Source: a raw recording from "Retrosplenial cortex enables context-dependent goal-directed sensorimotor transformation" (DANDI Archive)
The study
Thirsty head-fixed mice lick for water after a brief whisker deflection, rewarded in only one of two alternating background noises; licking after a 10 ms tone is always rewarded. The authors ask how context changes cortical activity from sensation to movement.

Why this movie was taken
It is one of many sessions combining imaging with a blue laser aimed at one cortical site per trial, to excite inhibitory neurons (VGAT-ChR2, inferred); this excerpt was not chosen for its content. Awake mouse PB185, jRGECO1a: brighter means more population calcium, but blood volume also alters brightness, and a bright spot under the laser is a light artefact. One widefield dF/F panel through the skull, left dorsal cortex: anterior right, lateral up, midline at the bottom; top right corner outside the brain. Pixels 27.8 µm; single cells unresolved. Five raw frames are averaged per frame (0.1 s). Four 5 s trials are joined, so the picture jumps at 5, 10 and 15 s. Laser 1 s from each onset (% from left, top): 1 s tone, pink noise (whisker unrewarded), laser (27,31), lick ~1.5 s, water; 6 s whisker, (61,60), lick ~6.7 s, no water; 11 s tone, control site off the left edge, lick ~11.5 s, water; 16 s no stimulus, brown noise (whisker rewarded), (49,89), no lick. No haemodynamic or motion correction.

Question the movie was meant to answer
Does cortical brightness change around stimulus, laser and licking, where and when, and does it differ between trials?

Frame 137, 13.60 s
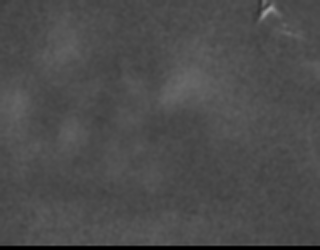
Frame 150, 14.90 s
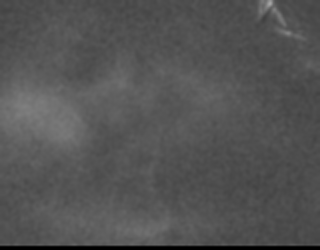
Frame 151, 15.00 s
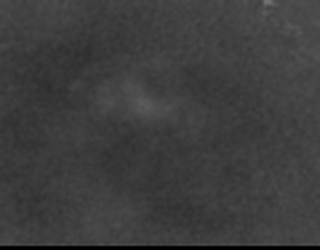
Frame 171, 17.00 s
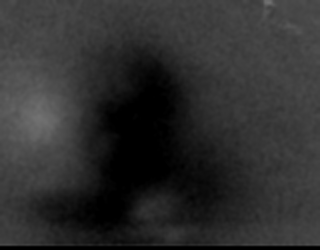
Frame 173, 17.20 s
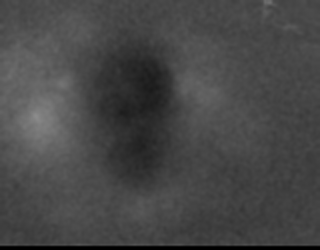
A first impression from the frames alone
Under constant laser the silence changes shape: its anterior part recovers while a lateral column deepens. Seen: at 16.4 s darkness surrounds the midline spot, extends well anterior and leaves an active centrolateral island. At 17.0 s, with the laser still on, the anterior part is much lighter, but a mediolateral column including the former island is at the bottom of the range. A fixed zone of light-driven inhibition would keep its shape. Inference: direct inhibition may be joined by withdrawal of excitation through connected areas, with some areas adapting or regaining drive and others being pulled down late. An ongoing spontaneous pause in the lateral part is the main alternative, supported by its slower recovery at 17.2 s.

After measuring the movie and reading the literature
Silenced cortex changes shape in one trial
While a laser near the midline quieted much of one mouse's left cortex for a second, one patch at first stayed brighter than its darkened surroundings and then went dark too, but this was seen in a single trial, so whether the laser or ordinary brain activity reshaped the silence is untested.

The decisive test cannot be run: this laser site occurs in one trial, and the reshaping needs an average over many. What follows is seen once.

A blue laser near the midline, over retrosplenial cortex, is presumed to excite inhibitory neurons. In this no-stimulus, no-lick trial much of the hemisphere darkened within 0.1-0.2 s and brightened again within about 0.2 s of light-off. The centre fell below every non-laser frame sampled in this mouse. Suppression beyond the spot agrees with the source paper and with known withdrawal of excitation.

Did the silence change shape? Partly. A centrolateral island stood brighter than its ring in 5 of 6 frames from 16.0 to 16.5 s, then sat below it in 7 of 7 from 16.7 to 17.3 s. Its fall, -4.2%, exceeds all 105 overlapping non-laser windows (about ten independent), and is -3.1% without the brightest frame. Against this, the same spot often flashes unaided and 1 of 3 control-site trials of this mouse fell further, by 5.05%.

The anterior half is weak. Anterolateral and anteromedial boxes were equally dark early and late. A small anterolateral lightening began by 16.9 s, within ordinary fluctuation: 18.5% of null windows match it. The chosen 17.0 s frame starts at nominal light-off, and up to 18% of brain pixels are clipped.

The whole pattern was no less stable than usual: early-late correlation 0.67-0.69, with 82% of non-laser windows as low or lower. My reading (inference, 55%) is broadly stable suppression with ongoing activity superimposed. Late recruitment of centrolateral cortex remains possible (28%). The joint pattern appeared in 0 of 3 other cortical-site no-lick trials: in PB188 everything deepened, in PB185 at (16,31) both anteromedial and centrolateral cortex lightened, and in PB189 the laser spot confounds the centrolateral box.

Two results limit the controls. Posterolateral cortex darkened in 5 of 5 control-site no-lick trials (two mice), beyond all 77 overlapping sham windows, though not in 3 lick trials; so that beam may not be neutral, and the reason is untested. And the calcium-insensitive movie drifts by about 1%, so a small slow part of any darkening may not be calcium.

The test: average many no-stimulus trials at this site against non-laser and control-site trials, unclipped at 50 Hz with blood correction, mapping onset and recovery per pixel.

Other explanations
1. Late recruitment of centrolateral cortex by withdrawn excitation, with anterior areas regaining drive (reader's inference): about 28%; island half more likely than anterior half. For: island outside non-laser range; PB188 centrolateral -2.7 to -4.6; silencing spreads through coupling. Against: anterior early/late difference zero; PB188 anterior boxes deepen too (-3.1 to -4.3, -2.2 to -3.3); joint pattern 0 of 3.
2. A spontaneous pause of the column coinciding with the laser: about 8%. For: slow recovery. Against: deeper than any non-laser frame sampled.
3. Blood volume, movement, stray light or display: about 9%. The tdTomato movie is not flat: brain mean shifts reach -1.3% in the cortical-site lick trial and -0.9 and -1.2% in two control-site no-lick trials; the first has a large dark edge by eye (1st-percentile pixel -5.1). So about 1% of a slow darkening need not be calcium. It probably lacks ChR2, so it cannot test blood changes that follow silencing. Against as full account: target-trial changes are 3-4 times larger, patchy and switch within 0.1-0.2 s.
4. Common laser-onset dip and rebound: nine no-lick trials, mean rebound 0.25%, p=0.13, not established.
5. Control beam not inert: in 5 of 5 control-site no-lick jRGECO1a trials (PB185 three, PB189 two) posterolateral cortex fell 2.8-4.2%, beyond all 77 overlapping sham windows (lowest -2.29). In 3 control-site lick trials it did not (+0.14, -0.14, +0.37), and tdTomato control trials gave -0.1 to -1.2. Scatter, vision of the light and behaviour are not separated.

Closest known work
Nearest: PMC6892606 (opened, passages). Same: silencing in VGAT-ChR2 mice spreads beyond the light because withdrawn input quiets the surround; rebound at offset. Differs: spikes at about 1 mm scale, no cortex-wide map. Left as new: only the possible order of areas within the pulse, seen once here.
PMC13313688 (opened; source): same method; site-dependent suppression in averaged whisker trials. Differs: no within-pulse shape analysis found.
PMC8457825 (opened, passages): heterogeneous off-target effects of focal suppression in monkey V1; differs in species, opsin, scale.
PMC8795561 (opened, passages): VGAT-ChR2 silencing lowers CBV in connected areas; differs: 20 s stimuli, haemodynamic, S1FL/M1/S2 sites.
PMC8285666, PMC8324299: search listings only, not opened.

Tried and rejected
Anterior adaptation as a general zone: equal early/late means. Unusually unstable pattern: not found. Dip and rebound common to laser trials: p=0.13. Island as a one-frame flash only: my own first reading, rejected by the ring test.
Processing: the percentile subtraction is a fixed offset per pixel, so it cannot create a change over time. Averaging five raw frames (0.1 s) and 0.8 px smoothing blur onset, and light-off, but cannot make a half-second change. Clipping hides depth and flattens the column, making it look uniform. Joining trials is not the cause (join at 15.0 s). Excerpting matters most: one trial was cut from a session, so selection of an unusual-looking trial cannot be excluded.
Searches returned no title or abstract describing this sequence.

